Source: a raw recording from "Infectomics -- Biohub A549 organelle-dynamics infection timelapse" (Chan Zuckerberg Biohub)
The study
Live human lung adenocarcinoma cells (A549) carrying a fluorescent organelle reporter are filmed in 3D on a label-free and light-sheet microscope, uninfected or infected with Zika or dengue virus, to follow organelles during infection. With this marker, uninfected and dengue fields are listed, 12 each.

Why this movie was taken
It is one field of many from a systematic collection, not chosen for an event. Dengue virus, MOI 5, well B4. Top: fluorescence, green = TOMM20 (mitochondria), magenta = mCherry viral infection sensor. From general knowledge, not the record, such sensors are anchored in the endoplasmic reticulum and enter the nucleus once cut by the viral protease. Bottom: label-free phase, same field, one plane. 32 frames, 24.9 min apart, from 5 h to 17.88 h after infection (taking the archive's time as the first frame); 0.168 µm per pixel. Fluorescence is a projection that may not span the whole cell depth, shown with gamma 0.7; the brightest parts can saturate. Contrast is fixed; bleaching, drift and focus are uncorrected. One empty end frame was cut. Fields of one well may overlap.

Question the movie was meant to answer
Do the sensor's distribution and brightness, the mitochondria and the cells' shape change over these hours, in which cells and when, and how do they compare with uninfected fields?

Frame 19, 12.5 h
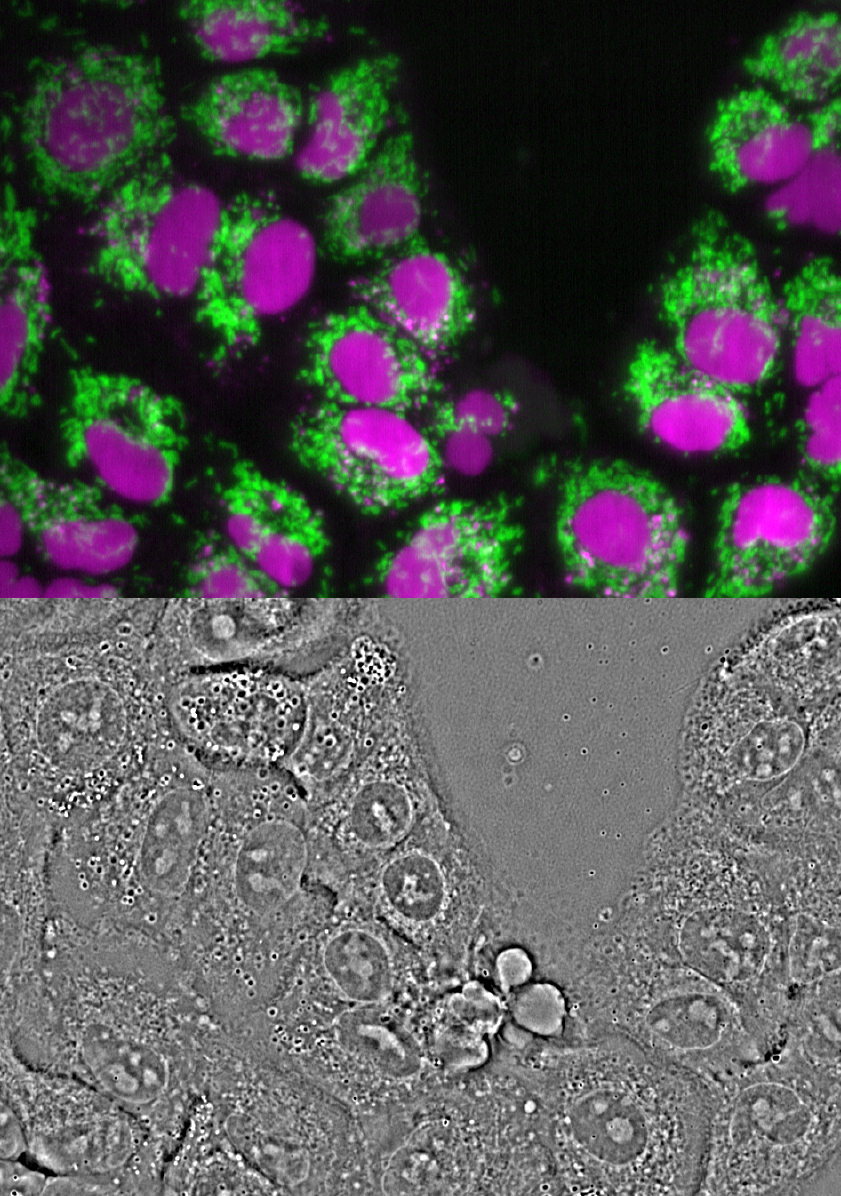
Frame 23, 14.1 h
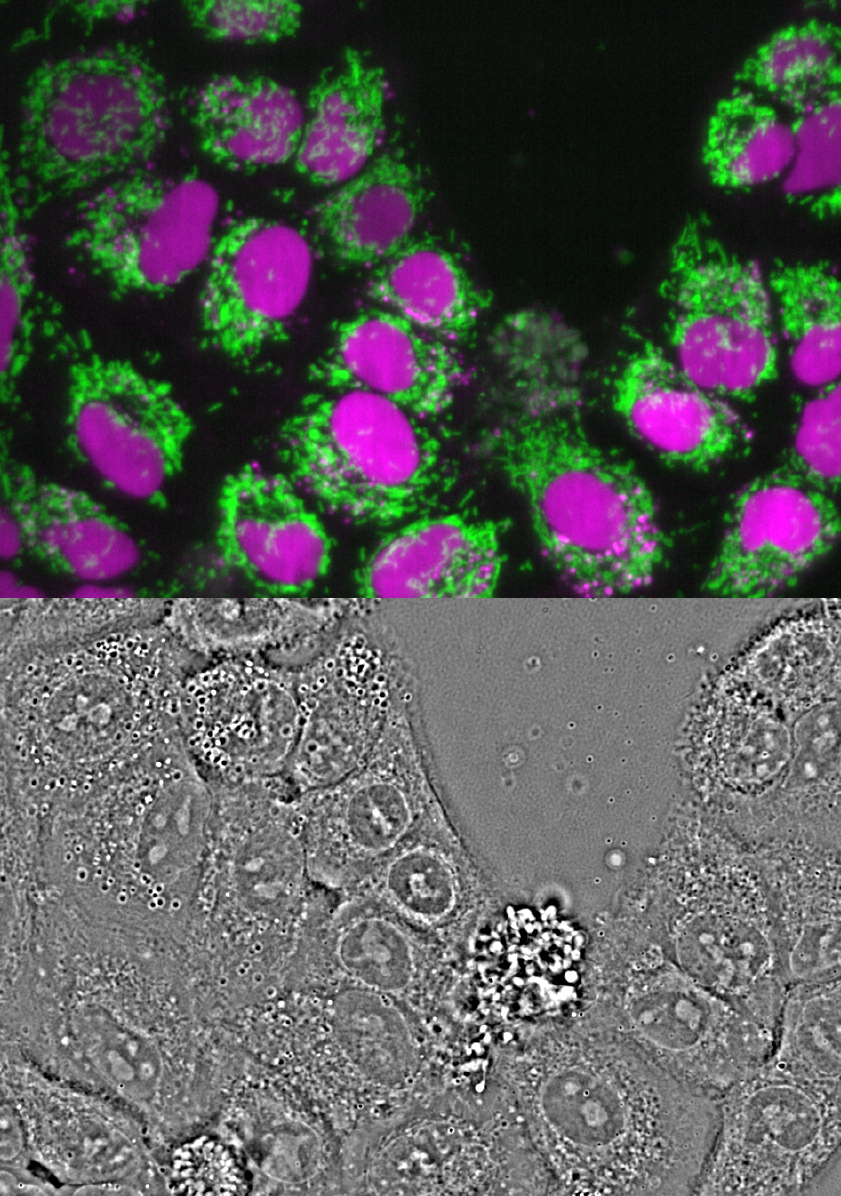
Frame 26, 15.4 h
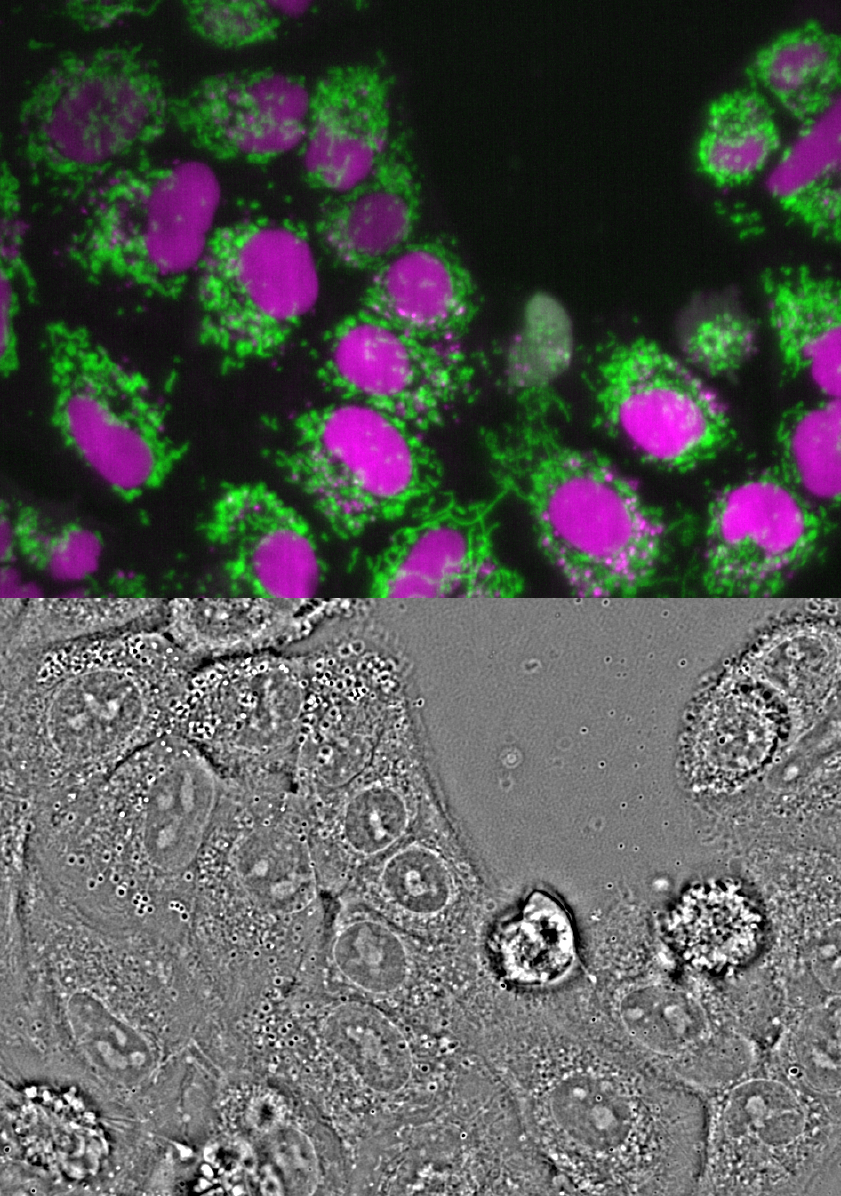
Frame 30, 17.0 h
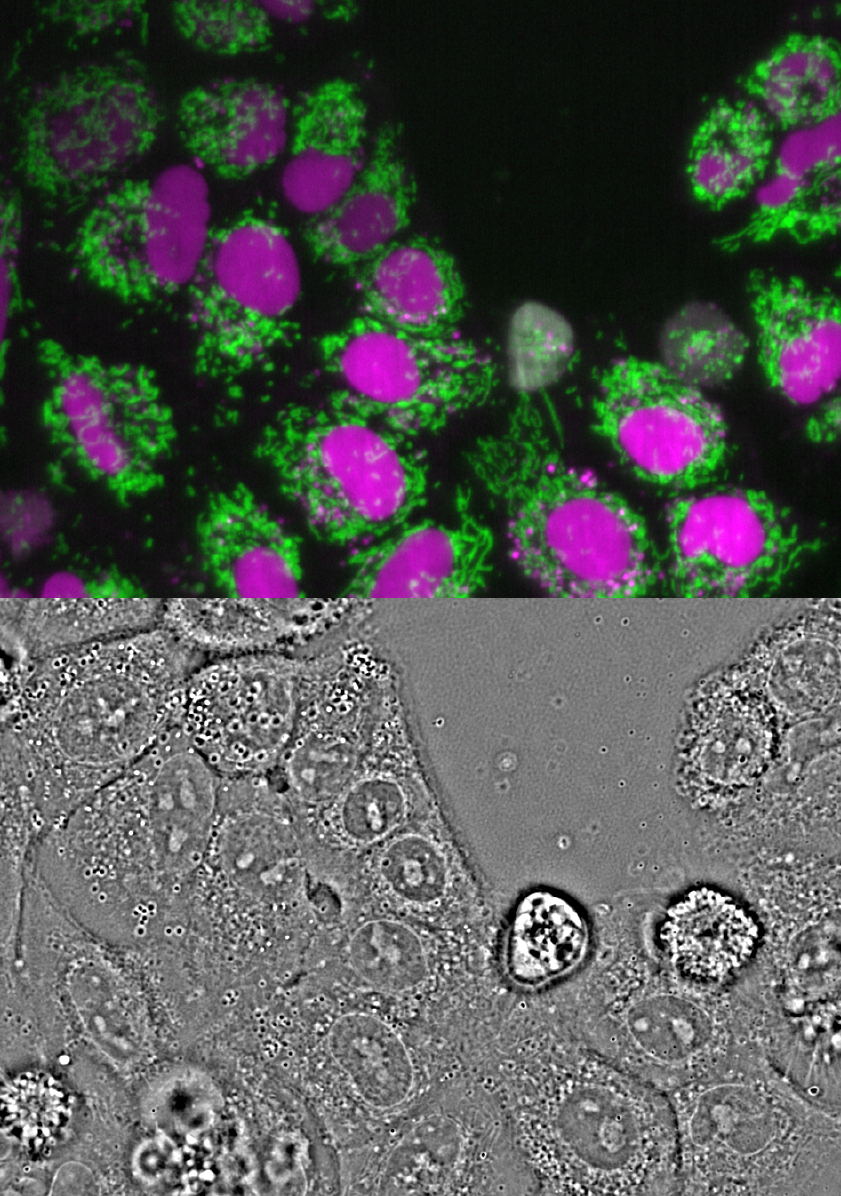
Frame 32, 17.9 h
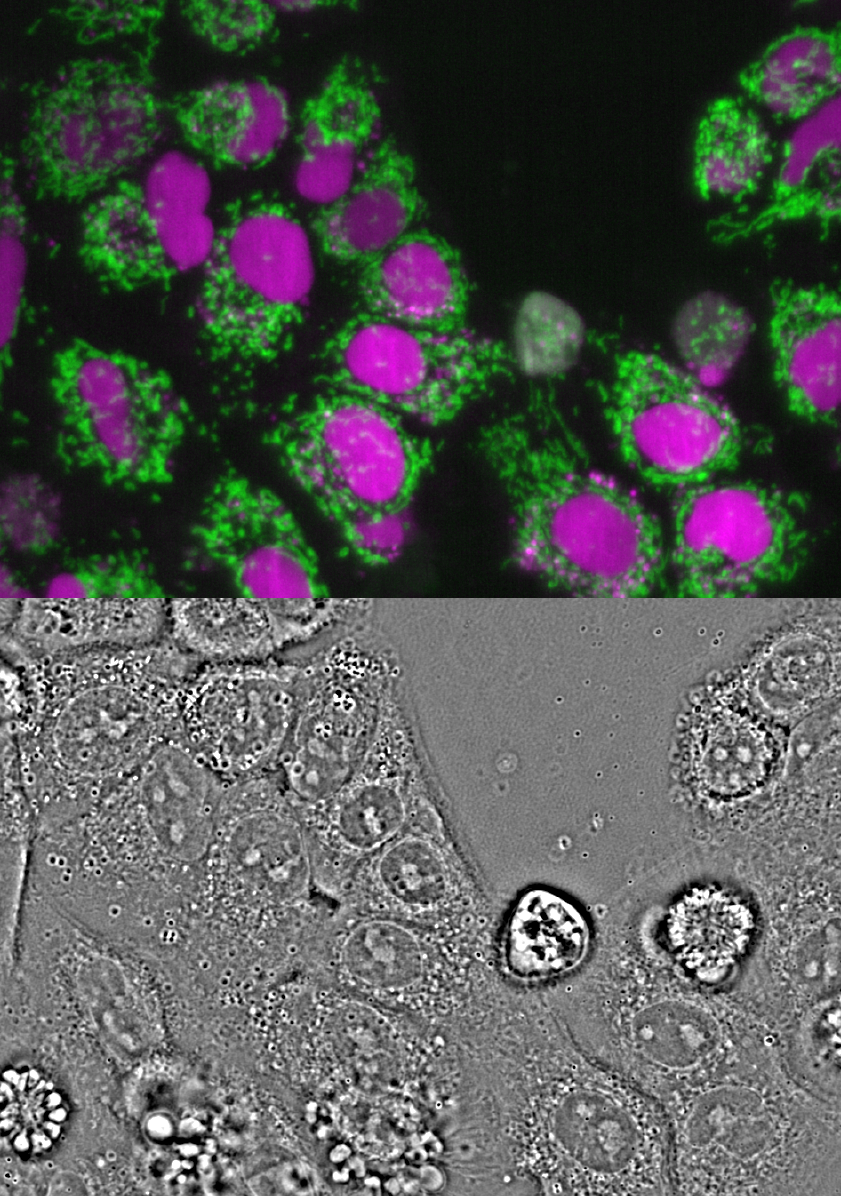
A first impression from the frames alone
Mitochondria look elongated, not fragmented, late in infection, including in two cells about to die. Seen: the cell right of the gap shows long TOMM20 threads at 13.7-14.1 h and is a blebbing cluster at 14.6 h. The bottom-edge daughter keeps long, branched threads for about 3 h and collapses by 17.9 h. The upper-right margin cell also gains long threads late. Known: dengue has been reported both to elongate mitochondria (through NS4B) and to cut mitofusins, which would favour fragmentation. Inference: elongation may be winning in some cells here, with fragmentation arriving only at collapse. Cell spreading or a flatter focal region could also make threads easier to see.

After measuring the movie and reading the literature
Long mitochondria in some cells near death
Three dengue-infected cells show long thread-like mitochondria, two of them until the frame before they die, but similar threads are also seen in uninfected cells and our measurements are too coarse to say whether the virus lengthens mitochondria.

First, what could not be tested: branch length per cell, matched for spread area between infected and uninfected cells, was not measured, and my coarser measure failed part of its own check. Some live cells score as low as dead ones, and a neighbour of the bottom-edge cell that looks shorter-threaded scores the same. Nulls below therefore weigh little.

The threads themselves are seen in 3 of 3 named cells. The cell right of the gap has a meshed tip at 13.7-14.1 h and is a shrunken cluster of dots one frame later. The bottom-edge cell keeps long branched threads through 17.5 h and is blebbing at 17.9 h. The upper-right cell shows threads in a thin protrusion at 17.0 and 17.9 h, smeared at 17.5 h. By the share of skeleton length in branches over 3 um, only the bottom-edge cell is persistently high, above the 90th uninfected percentile in 7 of 10 frames; the others are high only briefly.

Is this infection? Long threads are visible in 2 of 2 uninfected fields, from the first frame. From early to late, sharpness-restricted thread share rises in two of three B4 dengue fields and falls in the third and in A2; one uninfected field falls and one rises. Without that restriction late B4 fields average 0.224-0.230 against 0.194 and 0.211 uninfected, a small excess in the direction of elongation, absent in the A2 dengue well (0.196), and well is confounded with condition. Nuclear sensor brightness does not predict thread share, and a sensor-dim cell is among the most threaded by eye. The sensor is nuclear in B4 and not in the uninfected A4 frames viewed.

What remains concerns death. Four dying cells examined closely kept threads to within one or two frames of collapse. They are four of at least eight visible deaths, chosen by eye; the gap-tip cell does not clearly fit. Two rise in the measure just before death and one falls. Fragmentation in apoptosis is established (PMC9016351).

Print already holds both directions: elongation in Huh-7 (PMC13418484), mitofusin cleavage in A549 (PMC4696832), reviewed together (PMC12469820). The record has no paper.

Could the data handling produce it? Partly. A projection that may not span the cell, gamma display, reduced size and 25-minute steps can reveal, hide or join threads, and the upper-right cell's swing suggests this. The multi-hour threads in the bottom-edge cell are unlikely to be only that. I favour ordinary variation; virus-driven elongation in single cells is not excluded.

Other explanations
1. Dengue-driven elongation (NS4B / DRP1) in some cells: about 20%. For: reported in print; B persistently high; small late excess in B4. Against: A2 shows no excess, directions differ among B4 fields, no sensor link, long threads in uninfected cells. Mechanism entirely untested.
2. Focus, depth or projection making threads visible: about 30% as a contributor (not exclusive). For: C falls and returns across frames 30-32; sharpness fluctuates in every well. Against: sharpness and thread share uncorrelated across tiles (r 0.07 uninfected, 0.02 infected); Gaussian blur up to 1.3 px did not consistently lower A or B, which also shows the index is insensitive to blur and says nothing about depth.
3. Pre-death lengthening or stretching: about 8%. For: A rises from 0.19 to 0.31, and an A2 cell from 0.13 to 0.29, in the last frame before collapse. Against: another B4 cell falls, 0.42, 0.38, 0.27 over its last three frames; those swings are no larger than in live frames; no matched survivors.
4. Re-elongation after division in B: about 15% as a contributor; its lineage was not verified.

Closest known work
Nearest opened: PMC13418484 (find passages): dengue 2 in Huh-7 at 24 h, calls elongation a hallmark of dengue infection, by TOMM22 staining and electron microscopy. Same: outer-membrane import marker, dengue, elongation. Differs: hepatoma cells, fixed, later time; no following of single cells to death in the passages read.
PMC4696832 (opened, find passages): A549, dengue 2 at MOI 10; mitofusin cleavage and impaired fusion at 24 h, short mitochondria in cells expressing the protease. Same cell line; opposite direction.
PMC12469820 (opened, find passages): review citing both elongation (Barbier 2017, DRP1) and fragmentation (Yu 2015), so the contradiction is in print. Barbier 2017 was not found openly and not opened.
PMC9016351 (opened, find passages): fragmentation is a conserved part of apoptotic death; no virus.
Abstract only: PMC11166935 (label-free SARS-CoV-2 organelle tracking to death); PMC7920353 (influenza elongation).
Left as new: only a live single-cell description, at 25-minute steps, that four chosen dengue cells kept threads to within one or two frames of collapse.

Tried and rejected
Whole-field skeleton measures gave no infected-specific late rise and fluctuated between frames. A common focus step at frames 20-22, suspected by eye, was not a clean step when measured, and tile sharpness did not explain thread share. A link to nuclear sensor level was tested and not found. The dead-cell control worked only partly: dead boxes are low, but some live boxes are as low, and one collapsing cell (second B4, frame 25) gave 0.53 from 11 branches, too few to use. The neighbour comparison in a check did not separate B from a cell that looks shorter-threaded. Not run: per-cell segmentation, spread-area matching, scoring every death, uninfected deaths.

